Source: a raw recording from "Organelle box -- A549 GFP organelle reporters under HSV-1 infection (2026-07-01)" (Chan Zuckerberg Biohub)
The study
Live human lung adenocarcinoma cells (A549), each well carrying one GFP-tagged organelle marker, are left uninfected or given mCherry-tagged herpes simplex virus 1 (HSV-1) at MOI 3 and imaged by spinning-disk confocal every 3 h.

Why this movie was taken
It is one of 16 infected fields for the ACTB marker (well B4); 9 uninfected fields come from well A4. It was not chosen for what it shows. Top left: GFP-tagged ACTB (actin cytoskeleton), a maximum projection that may not span the cells' whole depth. Top right: label-free phase reconstructed from brightfield, one plane. Bottom left: the virus's mCherry, which fills infected cells, one plane. Bottom right: Hoechst (DNA), one plane. Seven frames, at 0, 3, 6, 9, 12, 15 and 18 h after virus was added; 0.351 µm per pixel. Fluorescence is reduced in size and shown at fixed contrast with gamma 0.7; the brightest parts can saturate. Bleaching, drift and focus are uncorrected. Cells can move, divide or detach unseen between frames, and single planes can miss parts of cells. Fields of one well may overlap and are not independent replicates.

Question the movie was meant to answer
Do the actin marker, cell shape, nuclei and viral mCherry signal change over 18 h after HSV-1 is added, and if so when and in which cells?

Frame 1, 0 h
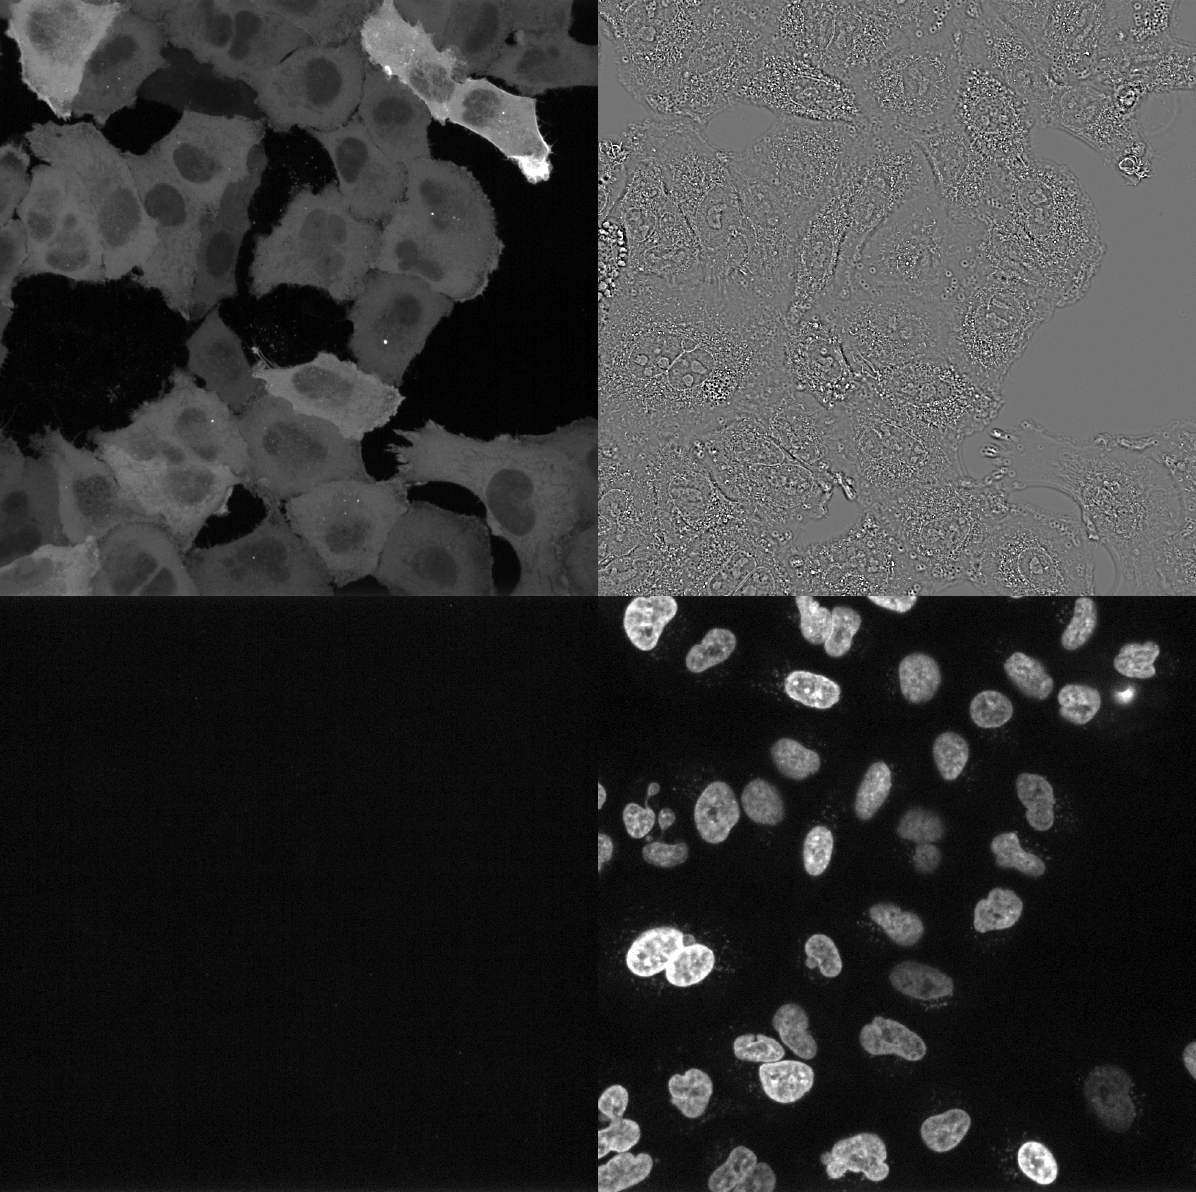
These A549 cells are lung epithelial tumour cells spread as a patchy sheet, and GFP-tagged ACTB reports where their β-actin is. Actin monomers cycle into filaments that push out the cell edge, support the cortex and brace cell contacts. HSV-1 enters by membrane fusion, its capsids travel along microtubules to the nucleus, and its genes are then expressed and its DNA replicated there. In other work infected cells often remodel actin, round up and displace host chromatin. The movie tests whether and when that happens here, with mCherry marking cells that express viral genes.

At 0 h the sheet looks uninfected: no cell has mCherry above background, as expected before viral expression, though virus may already be binding. ACTB is mostly diffuse in the cytoplasm and weaker over nuclei, with brighter ruffles and spiky protrusions at free edges, so the cells are spread and attached. Expression varies widely. Several apparent gaps actually hold ACTB-negative cells, including a large binucleate one, since phase and Hoechst show them; the large gap at the sheet's right margin is truly empty. Nuclei are in interphase, with textured chromatin. Some are lobed or fragmented, with micronuclei, so these irregularities predate any viral effect and should not later be credited to HSV-1.

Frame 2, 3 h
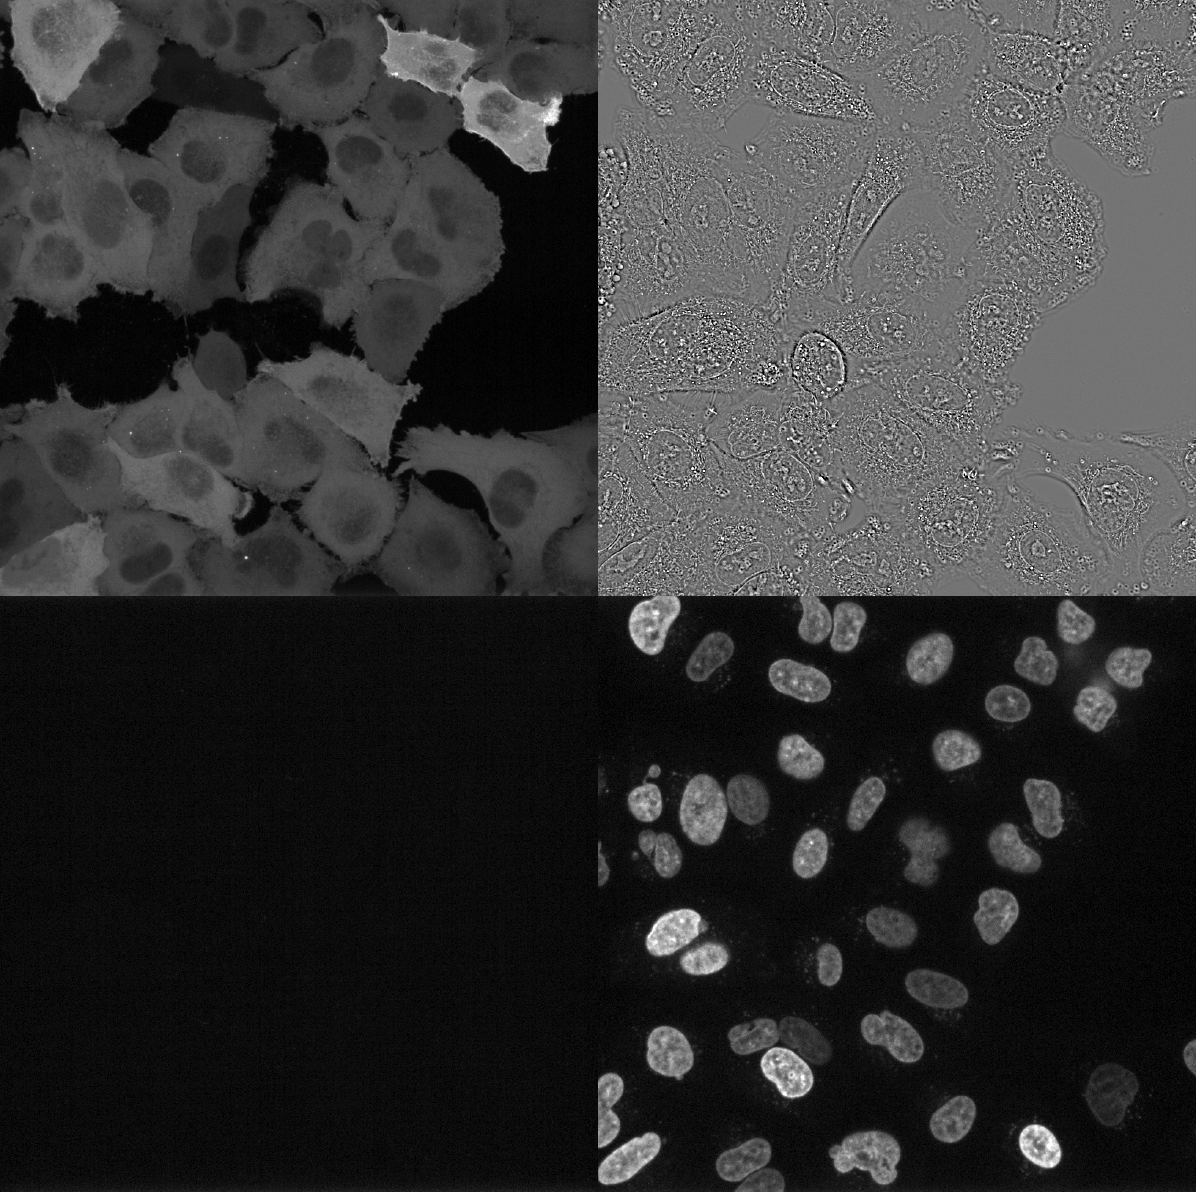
The cells are still in the silent part of infection: no mCherry rises above background. At 3 h, capsids could already have reached nuclei and immediate-early genes could be active, so this shows only that the reporter is not yet detectable, not that cells are uninfected.

The actin machinery keeps working normally. ACTB-bright cells keep ruffles and spikes at free edges, neighbours spread into the small gap low in the sheet, and the bright pair at the upper margin changes from drawn-out to compact, polygonal shapes.

One small, dim-ACTB cell mid-sheet loses its angular outline and rounds up, with a sharp phase rim. Its nucleus is smaller in this plane but not condensed into chromosomes, so it is not in metaphase; early infection, stress or approaching mitosis are all possible. The ACTB-negative binucleate cell also has a sharper outline, and its nuclei are now separate, perhaps through partial retraction. Elsewhere chromatin stays textured; dimmer Hoechst and crisper nuclear rims may be focus or bleaching, so I see no clear chromatin displacement.

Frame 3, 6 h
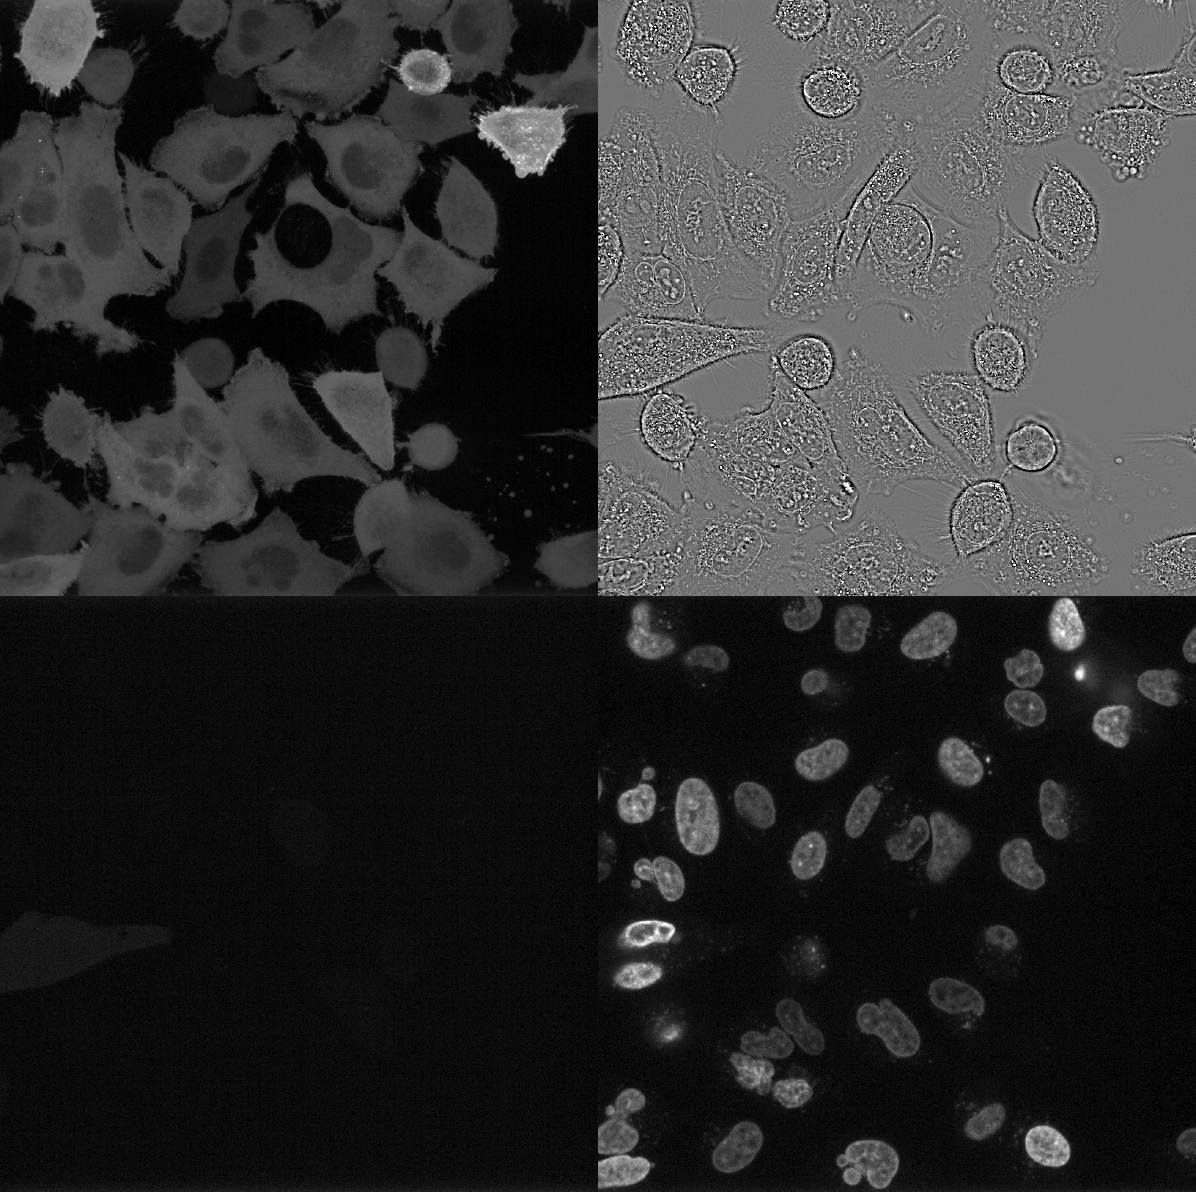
HSV-1 has begun visible gene expression, and the sheet is losing its hold on the substrate. mCherry is clearest in the ACTB-negative binucleate cell, which has contracted into a tapering shape. One of its nuclei now has Hoechst-bright chromatin around dark cavities, as expected if viral replication compartments push chromatin aside. A rounded, ACTB-negative cell mid-sheet is faintly mCherry-positive, while the ACTB-negative spindle touching it is not; the round cell sits in a hole in its ACTB-positive neighbour, either pressed into it or engulfed.

Many other cells round up or shrink while mCherry is undetectable or barely detectable, leaving thin retraction fibres and widening gaps. Uninfected fields become more covered over the same hours, so imaging alone does not explain this; adhesions and cortex are probably being remodelled early in infection. The fan-shaped cell at lower right has left debris and a retraction trail leading to a new round cell at its former edge, so it has probably rounded up rather than detached. The small cell that rounded by 3 h is still round, without condensed chromosomes, making prolonged mitosis unlikely.

In the lower cluster, the ACTB-bright cell's single nucleus has been replaced by two smaller, similarly stained ones, giving four in all. Division between frames is likely, though fragmentation or overlap is possible; ACTB levels have converged but not equalised, so fusion is not needed.

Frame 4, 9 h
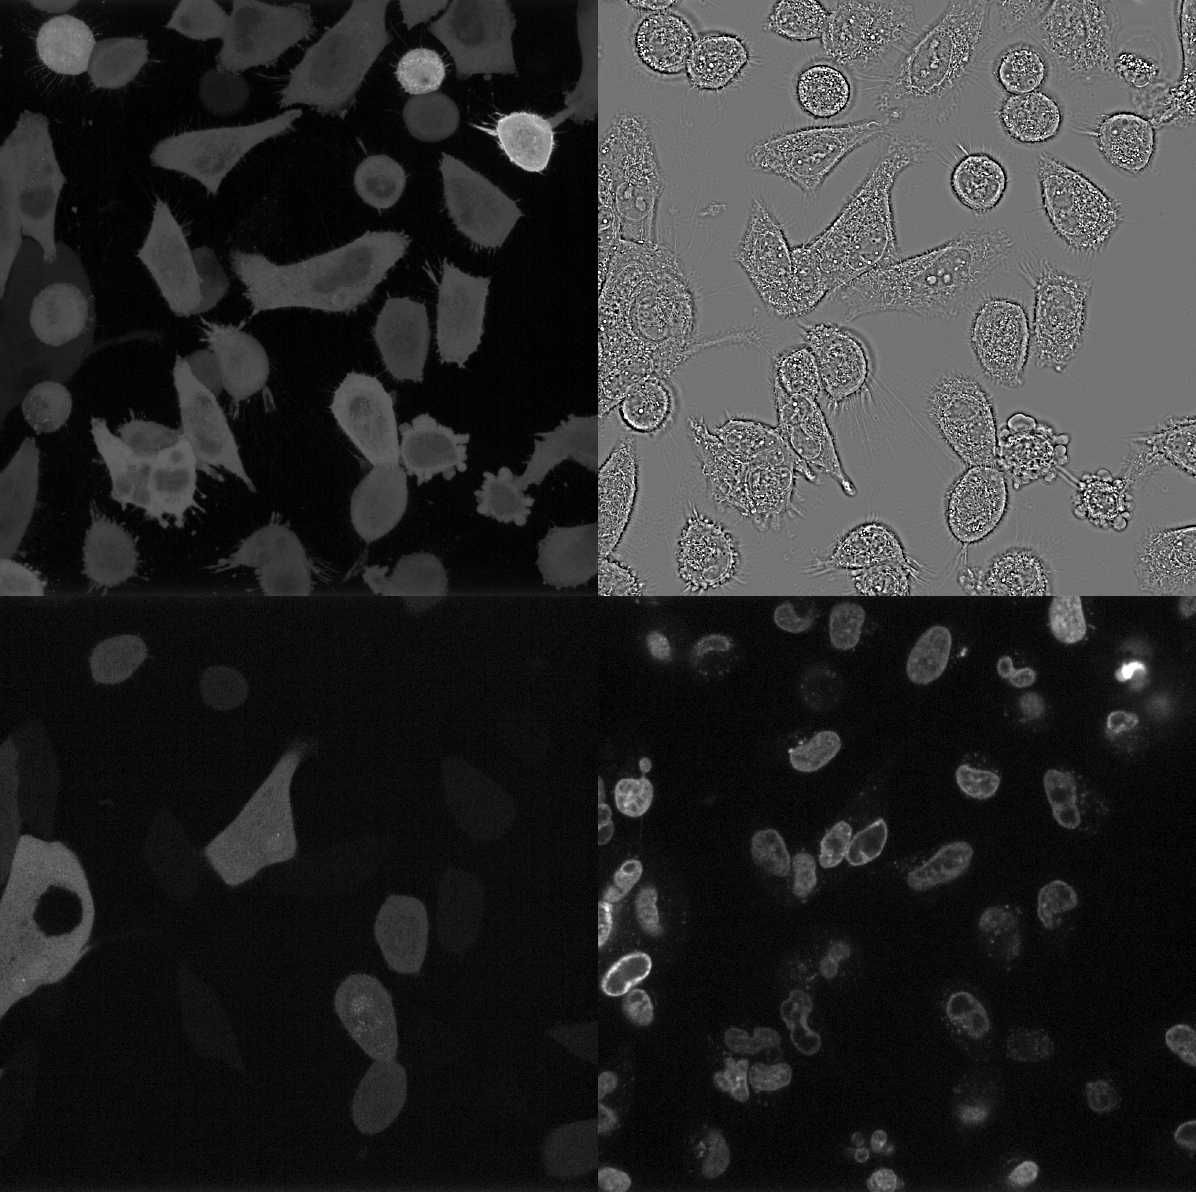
Infection has moved from a few cells to about half, and the sheet is breaking into separate, contracting cells. mCherry is bright in the former binucleate cell and an ACTB-negative mid-sheet cell, clear in several ACTB-positive cells, and faint in others, so viral expression is asynchronous. Several nuclei now have Hoechst-bright rims or crescents around darker interiors, consistent with replication compartments displacing chromatin.

Some infected cells appear to be fusing. The ACTB-negative mid-sheet round cell and the spindle beside it are now one mCherry-filled body with two nuclei, one strongly rimmed and one still partly textured, as expected if an infected cell joined a less advanced one. The former binucleate cell is larger, holds at least three nuclei and has gained even, weak ACTB, probably by taking in an ACTB-positive neighbour; a round, ACTB-positive, mCherry-negative cell occupies a hole in it. The mid-sheet hole has disappeared, arguing against stable engulfment there.

Elsewhere cells pull apart, leaving ACTB-positive retraction fibres. Two heavily blebbing cells without obvious mCherry now stand where one round cell did at 6 h, joined by a thin bridge and alike in ACTB and dim Hoechst. They are probably daughters that have not finished separating; blebbing is usual late in division, so it need not mean apoptosis.

The lower cluster's ACTB levels still differ and mCherry is absent there, though an elongated neighbour is faintly positive.

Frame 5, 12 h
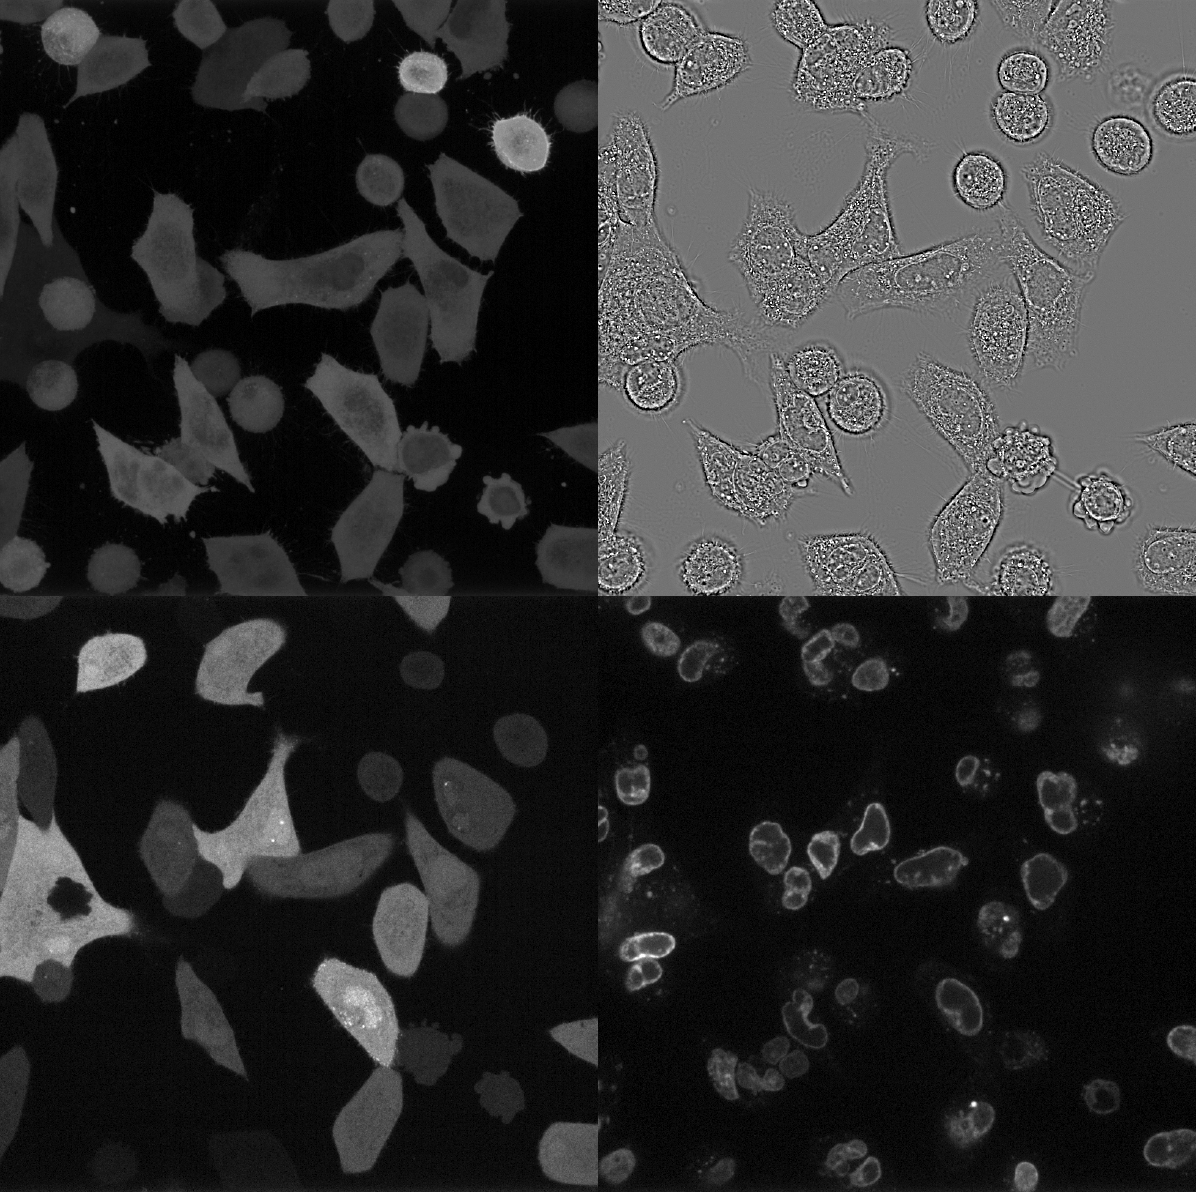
Viral expression now reaches most cells. mCherry rises strongly in the cells already positive at 9 h and appears in formerly negative ones, including, faintly and equally, both blebbing cells. Those two still bleb after 3 h and remain joined by their bridge, so separation has stalled and their cortex stays unstable without obvious lysis. The lower cluster and the round pair beside it still lack clear mCherry.

Chromatin displacement has advanced: many spread cells have smooth Hoechst rims around darker interiors, consistent with expanding replication compartments. In several cells mCherry is enriched over the nucleus or in small nuclear foci, whose nature I cannot tell.

Cell fusion probably continues. Near the upper margin, a round, ACTB-dim, mCherry-positive cell and a spread, ACTB-brighter, mCherry-negative neighbour are replaced by one spread body spanning both places. It has even mCherry, ACTB between the two former levels, and about three nuclear profiles instead of one. The new spread shape may thus come from the partner rather than from respreading; an unseen exchange of cells is the alternative.

Contraction is not one-way elsewhere either, as several mid-sheet and lower cells flatten into angular shapes. The brightest mCherry cells are mostly spread, while many round cells are dim or negative, so rounding does not simply follow reporter level. Adhesion is probably being remodelled rather than just lost.

The large former binucleate cell extends a pointed protrusion, still surrounding the mCherry-negative round cell.

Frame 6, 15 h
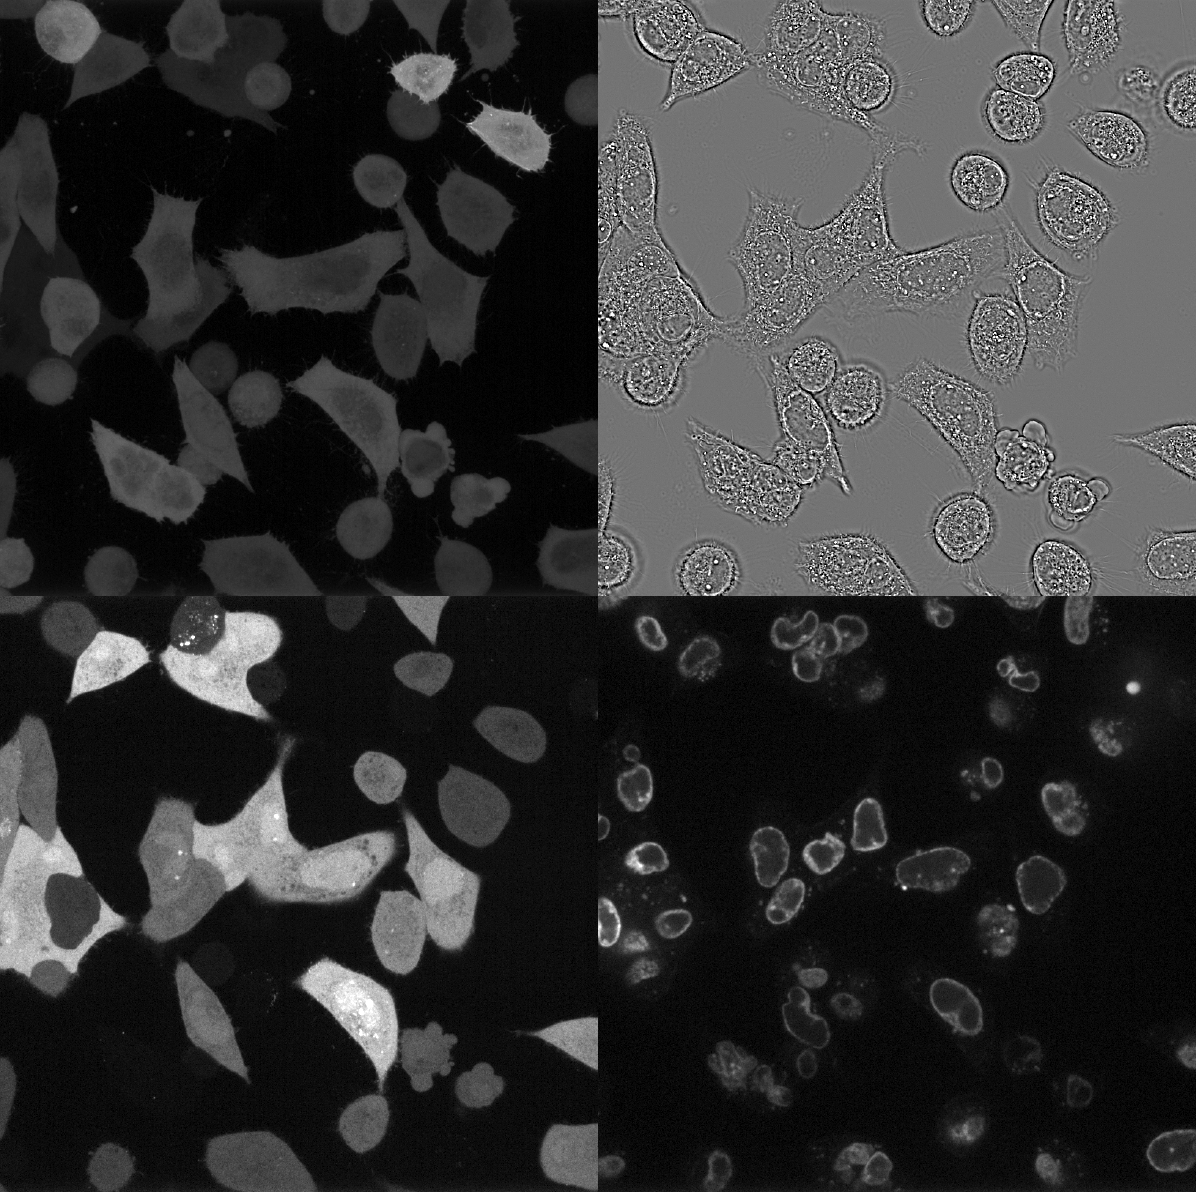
Viral expression keeps deepening, and adhesion now changes in opposite directions in different cells. The elongated mid-sheet cell and its lower-left neighbour gain mCherry strongly. In several positive cells mCherry is brighter over the nucleus, where thin Hoechst rims surround dark interiors, consistent with large replication compartments. Although mCherry is now similar across the elongated cell and its ACTB-negative neighbour, ACTB remains confined to the former, favouring contact or overlap over fusion.

The ACTB-bright cell near the upper-right margin respreads into a spiky, angular shape as its mCherry rises, so late viral expression does not prevent new adhesion. Meanwhile, the cell below the brightest mCherry cell rounds up, and an upper-right neighbour contracts. The two blebbing cells gain mCherry but persist, one with fewer, larger blebs.

The cell nested in the former binucleate cell enlarges and loses its scalloped outline; its faint mCherry may be its own or bleed-in from its host. The lower cluster still lacks clear mCherry.

